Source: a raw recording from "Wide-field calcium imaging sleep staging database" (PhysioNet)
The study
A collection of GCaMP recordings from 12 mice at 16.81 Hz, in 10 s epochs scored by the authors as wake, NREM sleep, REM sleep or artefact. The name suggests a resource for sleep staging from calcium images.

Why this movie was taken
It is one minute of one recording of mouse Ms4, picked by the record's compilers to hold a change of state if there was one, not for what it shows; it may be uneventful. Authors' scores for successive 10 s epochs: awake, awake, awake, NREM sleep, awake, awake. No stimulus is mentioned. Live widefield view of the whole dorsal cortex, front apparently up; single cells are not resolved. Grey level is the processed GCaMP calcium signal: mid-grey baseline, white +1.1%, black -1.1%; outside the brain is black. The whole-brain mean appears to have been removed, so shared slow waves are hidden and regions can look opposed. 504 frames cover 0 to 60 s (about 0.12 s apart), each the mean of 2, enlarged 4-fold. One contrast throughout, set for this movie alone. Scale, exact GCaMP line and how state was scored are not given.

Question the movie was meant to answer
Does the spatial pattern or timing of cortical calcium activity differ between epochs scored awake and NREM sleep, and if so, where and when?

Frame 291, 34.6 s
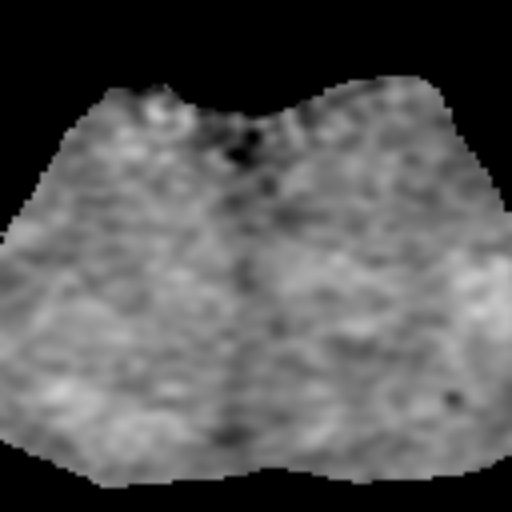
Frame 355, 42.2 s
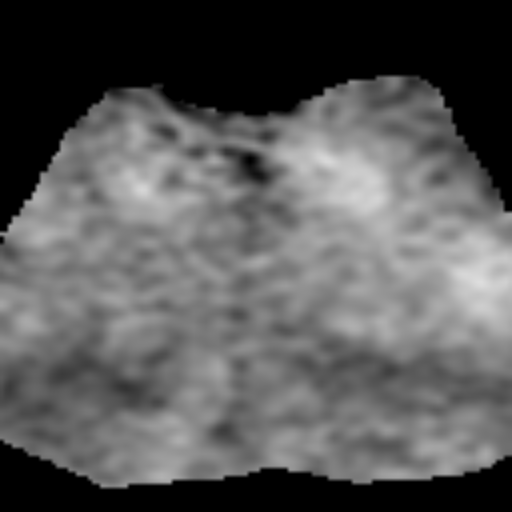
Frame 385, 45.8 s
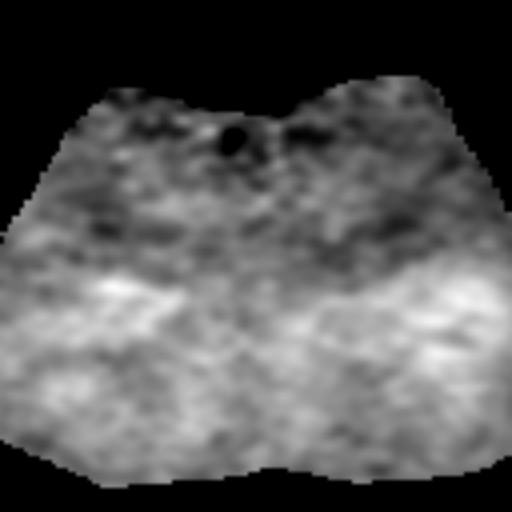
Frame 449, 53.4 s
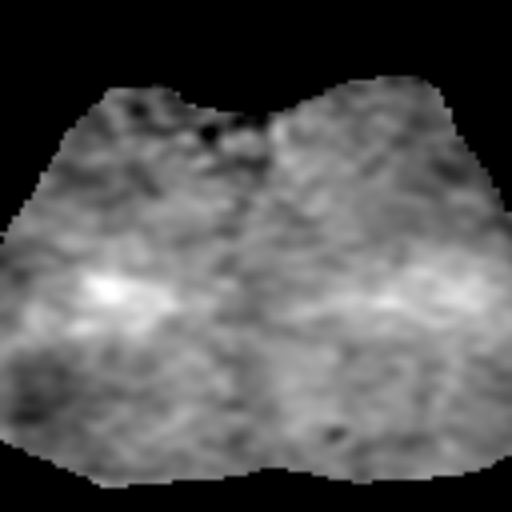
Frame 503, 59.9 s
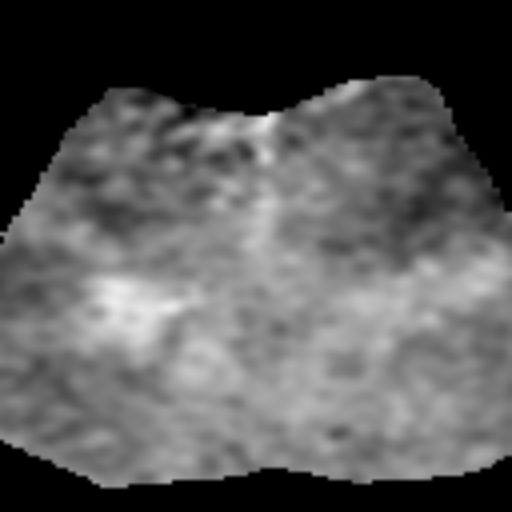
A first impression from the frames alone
After NREM, a territory that was usually low in early waking becomes persistently high for about 17 s. Seen: the bilateral band climbs over 2-3 s from about 42.5 s and stays above the whole-brain mean to the end, apart from a near-zero instant at 59.6 s. Frontal and visual areas keep switching around it, and it crosses the 50 s epoch boundary without a step. Inference: periods scored simply 'awake' hold at least two cortical regimes, perhaps quiet versus moving or whisking, and they differ more from each other than either obviously differs from the NREM epoch. Slow blood-volume change or loss of a global component through mean removal could also contribute. This matters for sleep staging because within-wake variation could dominate a classifier.

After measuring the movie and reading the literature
"Awake" minute ends in a REM-like brain pattern
After 10 seconds scored as non-REM sleep, one mouse is scored awake, yet for about 17 seconds its cortex holds a steady spatial pattern resembling, at lower strength, the one seen in the single REM bout opened from the same mouse; whether it was really awake, in REM or in between could not be tested.

The state of the mouse cannot be checked: EMG, EEG, video, reflectance and the global mean are absent. What follows concerns one event in one movie.

The observation is real. From about 42 s, after the NREM epoch, a mirror-symmetric somatosensory-parietal territory rises over two to three seconds above the whole-cortex mean and stays there to the end. It averages +0.47% at 45-60 s against -0.07% at 28-42 s, with no step at 50 s. The earlier low was intermittent. Clipping, splices and drift do not explain it.

The first reader inferred two kinds of wakefulness. The same mouse's other movies suggest another possibility. In Ms4_fc8 the band is high through three scored REM epochs and falls near the scored awakening. The late map here correlates 0.81 with that REM map, 0.76 without the band. Three of three REM epochs match the late map at 0.77-0.81; none of 19 other scored Ms4 epochs exceeds 0.45. The match holds in each third of the late window and in single frames, so averaging did not make it; rotated maps reach only 0.31, although a left-right flip reaches 0.54.

Several measurements count against calling it REM. The pattern has about 0.4 of REM amplitude. The band grows quiet as in REM, but fast visual and frontal activity stays at wake levels, which it does not in the REM bout's visual cortex. The match weakens near 54 s, and with the band excluded its longest run, 7.1 s, barely exceeds 5.1 s in another movie's NREM. REM-like maps appear briefly in NREM, in an earlier awake epoch here, and in scored waking of fc8. The REM-minus-wake axis was not specific. There is one REM bout, from one mouse.

Mean removal and blood volume could also have shaped the signal. Fine texture matches REM (r=0.74), as vessels or uneven expression would give, and removing fast shared components lowers the match to 0.60, though not to nothing. Sleep raises blood volume strongly (PMC7758068), so a vascular origin would not by itself favour waking.

I therefore hold as seen a sustained REM-like map under a wake label, and as inference that the animal was in unscored REM or intermediate sleep (0.4), against a waking regime (0.3); vascular or gain origin (0.3) overlaps both. 

The record has no paper. PMC9653484 already describes REM maps and REM-like states in NREM before REM; what remains is one sustained somatosensory-parietal example scored awake. EMG, theta, reflectance, scores after 60 s and further REM bouts would decide it.

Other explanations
1) A second waking regime, quiet or moving (first reader): 0.3. For: authors' score; fast visual and frontal activity is at wake levels; REM-like moments in scored wake of fc8 and at 10-20 s here; PMC9653484 reports distinct active and quiet wake maps and facial-movement-linked somatosensory activity. Against: 0 of 14 other awake epochs of Ms4 hold the map beyond r=0.45. Behaviour untested.
2) Slow blood-volume change, or uneven gain left by mean removal, as the main source of the signal: 0.3, not exclusive of sleep, which raises blood volume (PMC7758068). For: fine texture also matches REM (r=0.74), as vessels or uneven expression would give; r falls to 0.60 after removing fast components. Against: fast fluctuation maps correlate weakly and negatively with the late map (-0.12 to -0.34) and removing the first component from each movie leaves r=0.79. Needs the reflectance channel and global mean; cannot be run.
3) Rebound specific to awakening: 0.1. Against: 3 of 3 other Ms4 sleep-to-wake passages lack a rise within the first seconds; one mouse only.
4) Clipping, splice or display drift: under 0.05.

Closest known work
PMC9653484 (opened, passages) is nearest: mouse cortex-wide calcium imaging with global signal removal. Same: retrosplenial activity up and motor cortex down in REM; REM-like states in NREM, increasing in the 20 s before REM and before microarousals; active and quiet wake differ. Differs: REM centred on visual and retrosplenial cortex, somatosensory more active in NREM; passages read do not describe a sustained REM-like map in epochs scored awake. Captions suggest Fig. 1d-e, 4 and 6 plot relevant maps; not viewable. Left as new: one event of about 17 s, with a strong somatosensory-parietal band, under a wake label.
PMC7758068 (opened, passages): large blood-volume rises in NREM and REM in somatosensory cortex; supports the vascular rival; no cortex-wide calcium map.
PMC13474266 (not opened; abstract opening): fixed epochs obscure intermediate mouse states in EEG/EMG; no imaging.
PMC13408869 (not opened; abstract opening): wide-field blood volume and metabolism in mouse sleep.

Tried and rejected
Inversion of the early-wake map: not supported; late versus 0-10 s r=0.09 on the loose mask, -0.38 on the stricter one.
Change-map similarity to the fc8 REM-minus-wake axis: not specific. The late window scores 0.70, but of 26 overlapping non-REM windows (not independent, fc8 wake left out) one reaches 0.84 and two 0.67. Dropped as evidence; the 19 non-overlapping scored epochs including fc8 wake replace it.
Run length at r>0.4 with REM: 9.6 s here, 4.8 s in fc3, 0.6 s in fc1, 32.3 s in fc8 (whole mask). With the band excluded it is 7.1 s here against 5.1 s in fc3, a small margin.
Spectra: mixed; band quiet as in REM, visual and frontal cortex not. Theta is beyond the 4.2 Hz usable limit.
First fast component correlates 0.34-0.37 with the late map here, 0.55 in fc8 0-30 s.
A folder for a sixth movie (other8) was on disk; I did not open or use it, to keep to the five-movie limit.

